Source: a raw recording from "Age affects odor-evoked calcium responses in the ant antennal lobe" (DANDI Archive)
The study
The authors image odour responses in the antennal lobe of living clonal raider ants (Ooceraea biroi) and ask whether odour coding differs between young, nurse-like (about two weeks) and older, forager-like (about two months) workers. Stimuli are five general odorants, two alarm pheromones, or paraffin oil solvent.

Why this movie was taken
It is one of many single-trial recordings, not chosen for what it shows. A 61-day-old worker receives 48% 4-methyl-3-heptanol (alarm pheromone), triggered from 2.4 to 7.4 s. GCaMP6s reports calcium in Orco-positive olfactory sensory axons in the glomeruli. Right antennal lobe, two-photon; up is lateral, right is anterior (the picture may be rotated or mirrored). Top row: mean of 4 planes 25-70 µm deep; bottom row: mean of 4 planes 85-130 µm deep. Left: fluorescence, contrast fixed per row; right: dF/F against the first 3 volumes (dark grey none, brighter a rise, black a fall). 40 volumes, 1.21 s apart, 0 to 47.18 s; 0.385 µm pixels. Only 8 of 33 planes are used, so other glomeruli are missed. Planes are aligned in x and y only: depth shifts can cause flicker or mottling, and bleaching slow dimming.

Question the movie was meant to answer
Does calcium in the sensory axons change around the odour pulse, and if so where, when and for how long?

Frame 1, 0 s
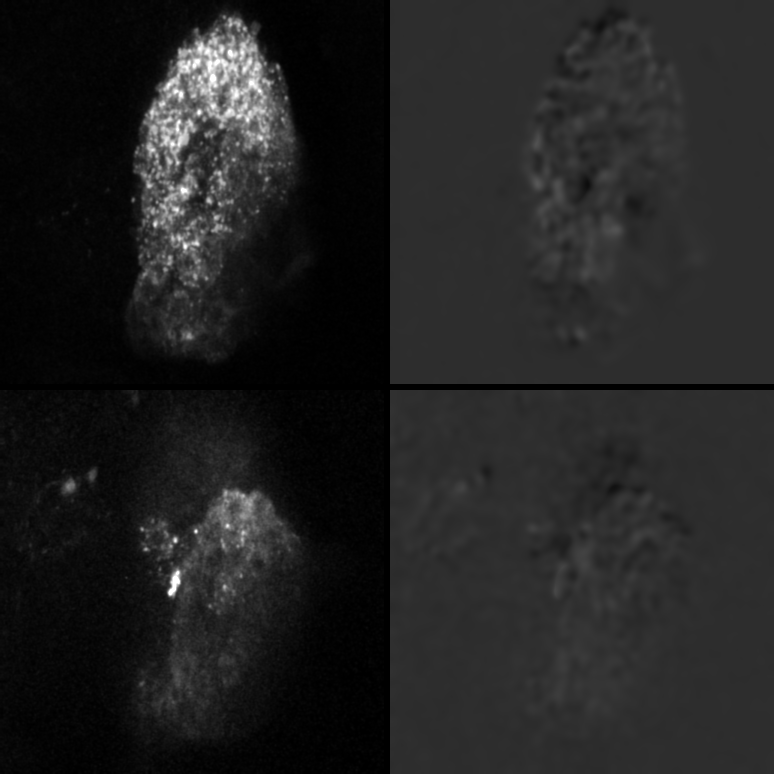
The antennal lobe is at rest, before the alarm pheromone arrives. It is the ant's first olfactory relay: sensory neurons in the antenna send axons here, and those expressing the same odorant receptor generally converge on one glomerulus, where they contact projection neurons and local interneurons. Each receptor pairs with Orco to form an odour-gated cation channel. Odour binding depolarises the neuron, spikes travel down the antennal nerve, and calcium enters the axon terminals through voltage-gated channels and drives transmitter release. GCaMP6s therefore reports the input to the lobe, not the output of its projection neurons.

In the superficial planes the terminals fill the lobe with dense puncta, brightest laterally and posteriorly; the deeper neuropil is dimmer, with a few intense spots at its posterior edge. This resting pattern mixes axon density, GCaMP level, baseline calcium and optical depth, so brightness here does not mean odour activity. The dF/F shows only faint mixed mottling, probably from small movements, and no glomerulus-sized rise; because this volume is part of the baseline, near-zero values are expected.

The pulse of 4-methyl-3-heptanol will test which axons respond. Earlier work in this species found that alarm pheromones activate only a few glomeruli, so a response could be small and local.

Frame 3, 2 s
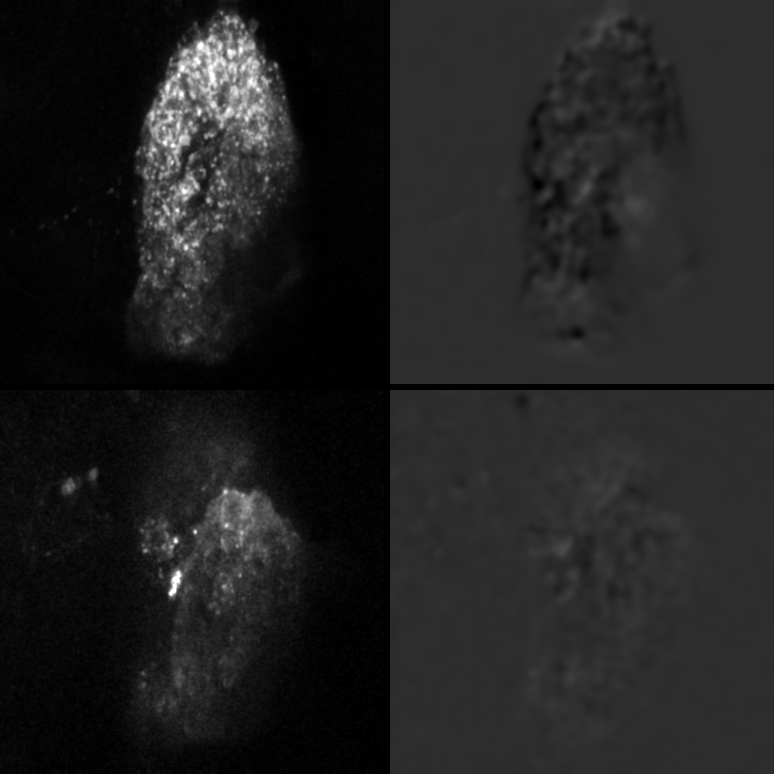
The sensory axons show no convincing odour response yet. This volume starts at about the moment the valve is triggered, and the pheromone must still reach the antenna, open the receptor channels and send spikes to the lobe, so little calcium entry is expected.

The superficial dF/F is more mottled, but its pattern fits the lobe shifting slightly, probably in depth. The posterior rim and a medial spot that read high at rest now read low, while a faint anterior patch does the reverse. The puncta also change texture, and a thin string of beaded processes comes into view just behind the lobe. Calcium entering one receptor's terminals should instead brighten a whole glomerulus and persist over several volumes. The anterior patch is the one place to recheck, but it is no stronger than the flicker so far. The deep neuropil is nearly flat.

This volume also belongs to the baseline, so any very early rise here would be partly subtracted.

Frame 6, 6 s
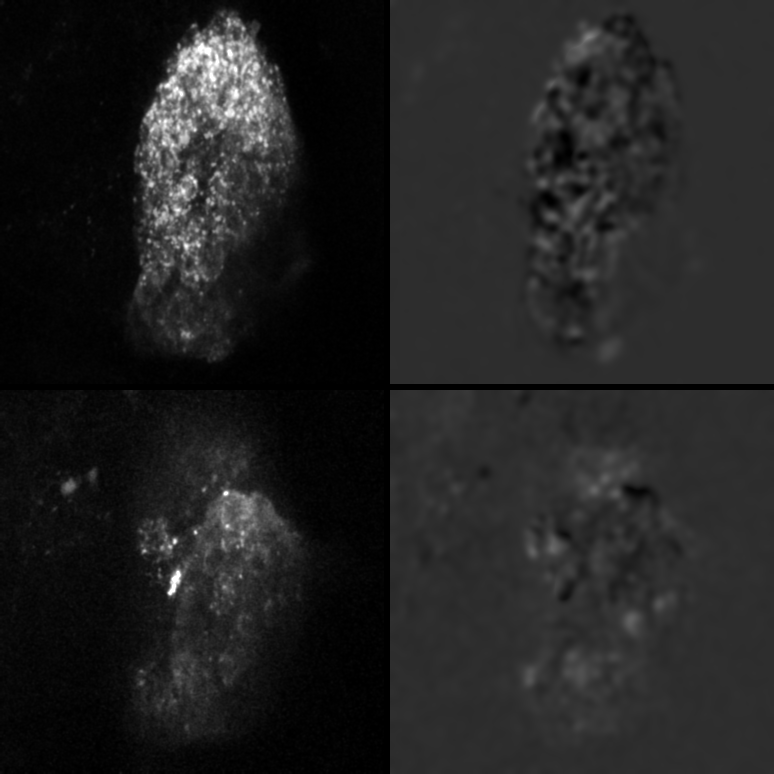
The lobe is now inside the odour window, but it is also moving, so any calcium entry into the sensory axons is still only a candidate. From 4 to 6 s, rises and falls grow side by side across the superficial neuropil and individual puncta change. In the deeper planes, new puncta appear laterally, beside a dark rim. Together these suggest tissue shifting in depth. The shift need not be part of an alarm reaction: the same lateral brightening appears at about this time when this ant receives ethylpyrazine, a general odorant.

The best candidates for odour-driven input are two compact spots at the anterior side of the deep neuropil, barely detectable at 5 s and clear at 6 s, and one at the medial edge of the superficial lobe, faint at 5 s and stronger at 6 s. The larger deep spot and the medial spot are each about 40-50% above baseline at 6 s. They are rounded and lack an obvious matching loss beside them, as expected if one receptor's axons load with calcium. Broader posteromedial brightening in the deep planes is less specific. Persistence beyond the movement would support a response. The anterior superficial patch at 2 s has gone, so it was probably flicker.

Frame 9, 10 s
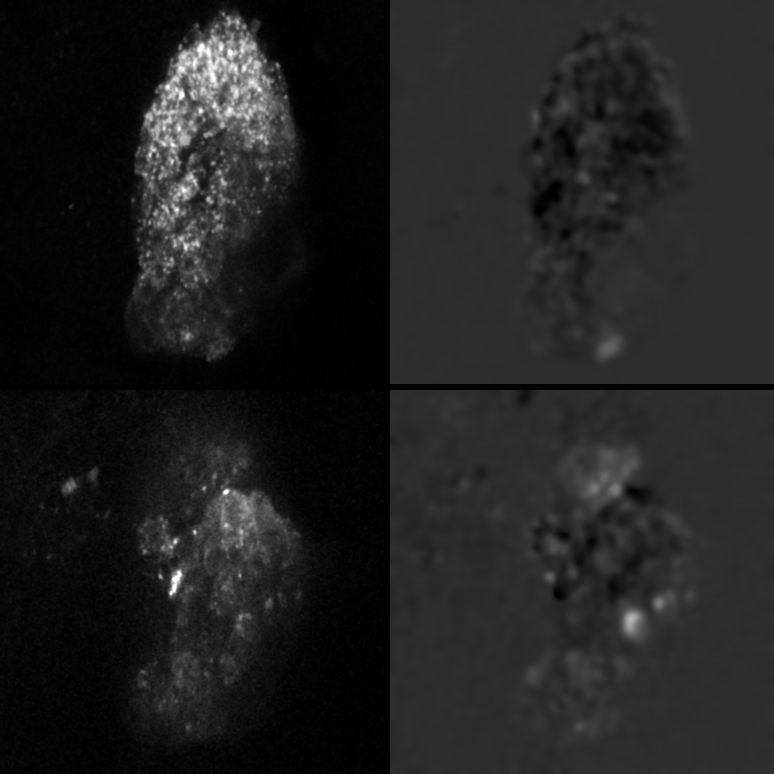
A few groups of sensory axons are now clearly responding to the alarm pheromone. The larger deep anterior spot and the one at the medial edge of the superficial lobe strengthen from 6 to 7 s, hold at 8 s and are still strong at 10 s, the deep one at its brightest yet. The smaller deep spot beside it also persists, with a faint third one farther anterior. At 8 s the deep lateral and posteromedial brightening almost vanishes, then returns at 10 s, so that was tissue shifting in depth. The compact spots survive the shift in both directions, as calcium within fixed terminals should.

Each spot is probably a glomerulus, or part of one. Their calcium outlasts valve closure at 7.4 s, probably through lingering odour, continued firing and slow GCaMP6s decay. Most imaged neuropil shows no such rise, matching the sparse alarm coding reported earlier. The broader superficial dimming could be depth shift or bleaching, so it is not evidence of inhibition.

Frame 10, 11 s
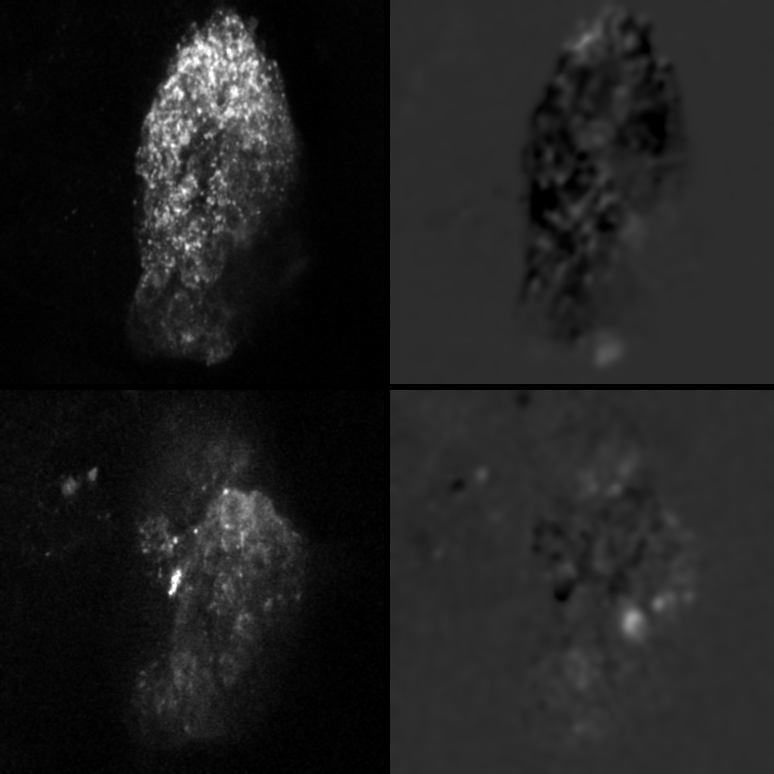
The responding sensory axons still hold raised calcium about 4 s after the valve closed, and the changes in strength at 11 s fit movement better than calcium clearance. The large deep anterior spot is about as strong as at 10 s, and its two smaller anterior neighbours persist. The superficial medial spot is dimmer, but the large spot and its nearest neighbour also dip slightly, and all of this happens as the deep lateral brightening fades, as it did at 8 s when the deep spots also dipped briefly. Axons carrying different receptors need not lose calcium in step with a passing depth shift, so no group can yet be said to be recovering.

The lobe has shifted again: superficial puncta change texture, dark mottling deepens, a bright rim appears posterolaterally, and the deep lateral brightening mostly fades. A faint new patch at the anterior side of the superficial neuropil lies at almost the same lateral and anterior position as the large deep spot. It is probably the top of that glomerulus moving into the shallower planes rather than newly recruited axons. If so, part of any change in spot strength could also come from depth.

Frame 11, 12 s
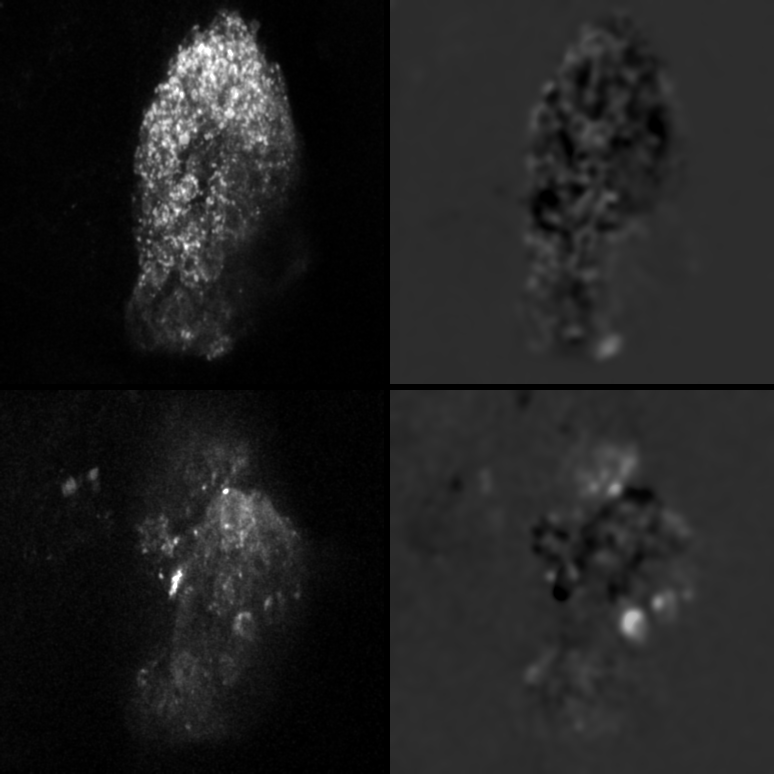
The responding sensory axons are still gaining calcium nearly 5 s after valve closure. The lobe has shifted again, since the deep lateral patch returns beside a dark rim, but that patch is about as strong as at 10 s, so the two volumes sample similar depths. Between them the large deep anterior spot, its nearest neighbour and the superficial medial spot all brighten; the large one rises from about 130% to about 150% above baseline. A joint gain at similar depth suggests that lingering pheromone is still driving firing, although an unseen change in section cannot be excluded.

The faint anterior patch in the superficial planes fades as the large spot strengthens, as expected if the top of that glomerulus has moved back out of them. The jump since 11 s therefore mixes depth with calcium.

In the raw fluorescence, the large spot now resolves into a small rounded body with a brighter rim. That supports a single glomerulus, with axon terminals perhaps concentrated in its outer layer, as in honeybees. The mottling elsewhere still shows no other clear responder.

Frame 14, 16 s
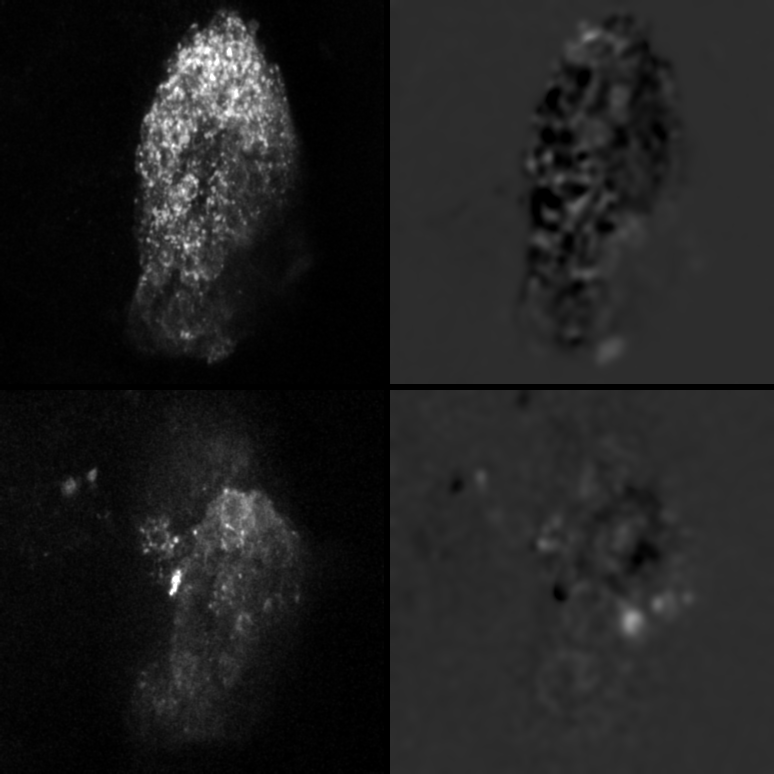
The responding sensory axons reach their strongest calcium signal at about 12-15 s, some 5-7 s after valve closure, and still hold it raised at 16 s. GCaMP6s decay usually takes a few seconds or less, so the indicator alone is unlikely to explain a peak this late. Lingering pheromone at the antenna, continued firing or slow calcium clearance probably contributes; this dose is high.

From 12 to 15 s, the lobe stays in roughly one position, as the deep lateral patch and its dark rim persist. The superficial medial spot weakens slightly, while the large deep anterior spot stays near its maximum, about 140-160% above baseline. At 16 s both are dimmer, and so is the nearest small spot, but the lateral patch has vanished, so the lobe has shifted again. Joint dips with loss of that patch also occurred at 8 and 11 s and reversed within one volume. The faint anterior patch returns in the superficial planes near the large deep spot, supporting the idea that it is the top of that glomerulus. The drop at 16 s is therefore no good evidence that calcium has begun to fall.

The smaller deep spots persist, with no convincing new responder.

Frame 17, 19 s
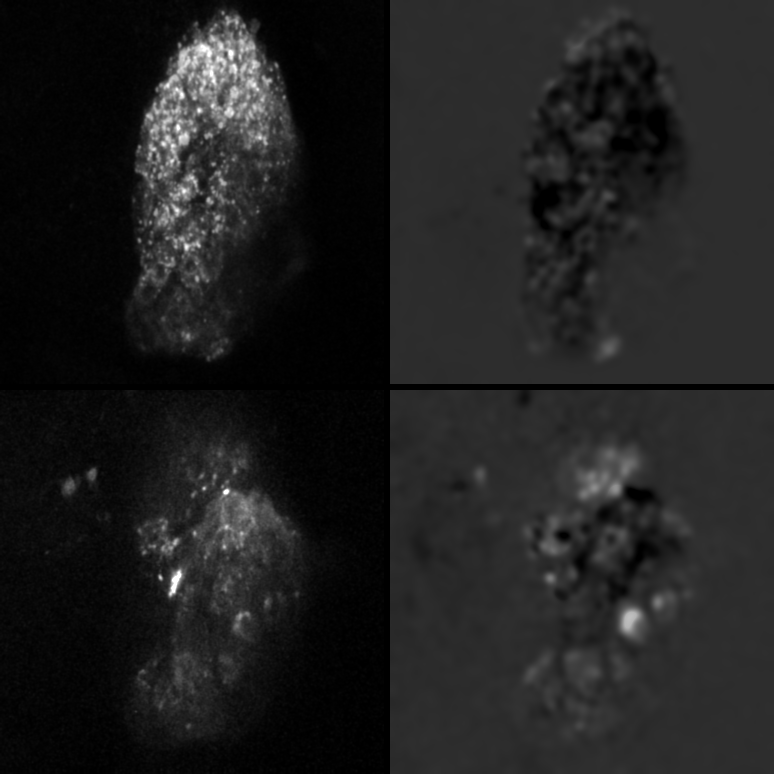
The responding sensory axons still hold raised calcium about 12 s after valve closure, so the alarm-pheromone input has far outlasted the pulse. The large deep anterior spot recovers at 17 s and holds almost the same average signal at 18 and 19 s, so its drop at 16 s was mostly depth and is weak evidence that its calcium had begun to fall. At 19 s its brightest part intensifies without a gain across the whole glomerulus, as expected if a different section is sampled. The superficial medial spot also persists with little net change. The nearest small deep spot remains, but the farthest is now barely visible, through either calcium clearance or movement.

The strong lateral brightening in the deep planes at 19 s is probably not a late response. It appears beside a dark rim as individual puncta like those of the lateral superficial lobe, while posteromedial brightening also returns. The faint anterior patch in the superficial planes has faded again. All this fits the lobe sinking slightly, carrying shallow axons into the deeper planes.

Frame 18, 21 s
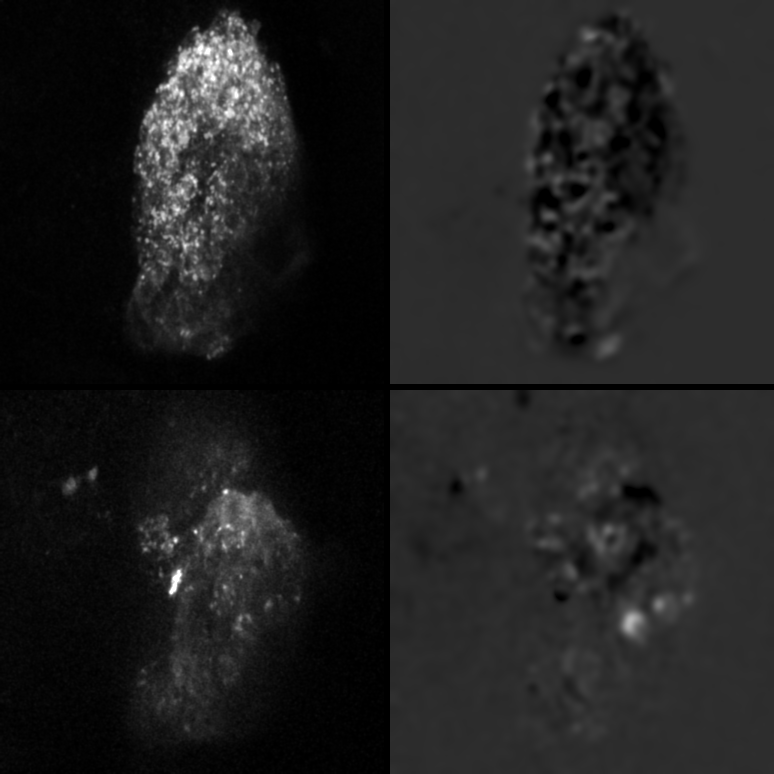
The responding sensory axons keep their raised calcium about 13 s after valve closure, while the possible late responses elsewhere mostly collapse. The strong deep lateral brightening falls to a few faint flecks and the posteromedial brightening nearly disappears within one volume. That abrupt joint loss, as individual puncta leave the lateral deep planes, supports the depth-shift explanation over synchronous calcium clearance.

The large deep anterior spot keeps the same average signal, losing only some of its brightest part, and its nearest neighbour barely changes. The farthest small spot is visible again, so its near-loss at 19 s was probably movement. The superficial medial spot also holds. Steady signals through such a clear shift show that calcium in these terminals, rather than a chance section, dominates what is seen, and that clearance is not yet detectable from one volume to the next.

The dark lateral rim remains and the superficial anterior patch has not clearly returned, so the lobe has probably moved only part of the way back. Fine superficial mottling shows no new glomerulus-sized response.

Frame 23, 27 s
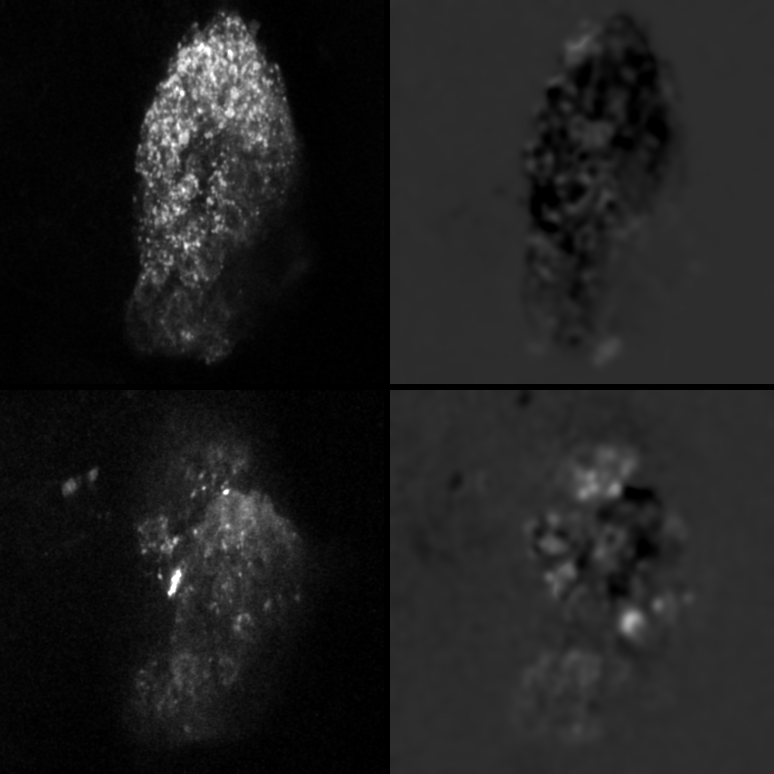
The responding sensory axons are probably clearing calcium, slowly and at different rates, about 19 s after valve closure. The lobe still shifts in depth: the deep lateral patch rises at 22 s, falls at 23 s and rebuilds by 27 s beside its dark rim, while posterior and medial mottling broadly follows. This makes 22 and 27 s a useful pair, because the lobe lies at roughly the same depth in both. Between them the superficial medial spot and the nearest small deep spot weaken, whereas the large deep anterior spot, after dipping at 23 s, remains nearly as bright. The weaker declines hinted at by 21 s are therefore less easily blamed on movement alone, though bleaching may contribute.

Axons carrying different receptors could outlast the odour differently if the large glomerulus's receptor is more sensitive and keeps driving firing as residual pheromone thins; strong calcium loading could also prolong its signal. This movie cannot separate those. No new glomerulus has convincingly joined.

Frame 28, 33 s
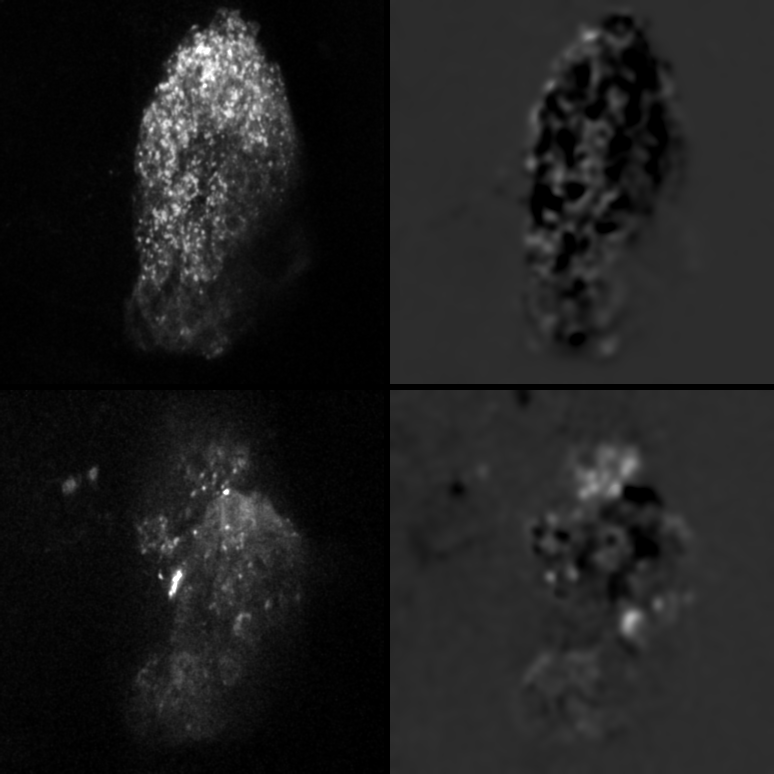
The responding sensory axons are clearing calcium only slowly, and the large deep anterior glomerulus remains about twice its baseline brightness some 25 s after valve closure. Its signal changes little from 27 to 33 s. The deep lateral patch weakens at 31 s and rebounds at 33 s, so the lobe is still shifting. At 19 s a lateral patch of similar strength accompanied a somewhat brighter large spot, which hints at real but modest calcium decline since then, with bleaching perhaps adding to it. The glomerulus looks more like a partial rim than a rounded body in the raw fluorescence at 33 s, so a different section through it could also contribute.

The superficial medial spot holds roughly steady to 31 s, then shrinks as the surrounding mottling deepens, so that last step may be movement. The small deep neighbours persist faintly. Residual pheromone still driving some firing probably explains this long tail better than GCaMP6s decay alone. No new glomerulus has clearly joined.

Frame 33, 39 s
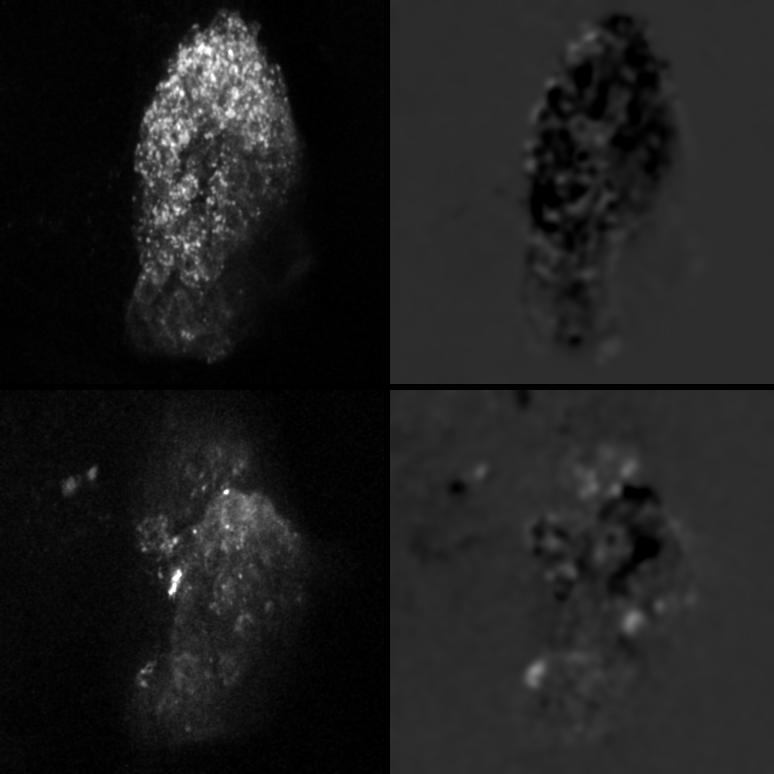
The sensory axons of the large deep anterior glomerulus now lose calcium more quickly, while a group in the deep posteromedial neuropil brightens late. The large glomerulus dims within one volume at 34 s and is only about half as far above baseline at 35-36 s as at its 12-15 s peak. The lateral patch is then no weaker than at 31 s, when the large spot was still strong, so depth is unlikely to explain the whole step. It shrinks at 38 s and regains only part of its average signal at 39 s. The superficial medial spot is now faint.

The posteromedial spot appears about 28 s after valve closure: it is distinct at 35 s, persists at 36 s, strengthens at 38 s and remains at 39 s, when a small cluster of bright puncta marks it in the raw fluorescence. It is brighter than the lateral patch alone would predict, which favours calcium in one glomerulus. However, the same puncta were faintly visible earlier and brightened weakly at 6-7 and 19 s with the lateral patch, so movement exaggerates the 38 s peak and a gradual change of section remains possible. If it is calcium, such a late start fits spontaneous firing or another stimulus better than direct drive by the pulse, though delayed contact with residual pheromone is possible.

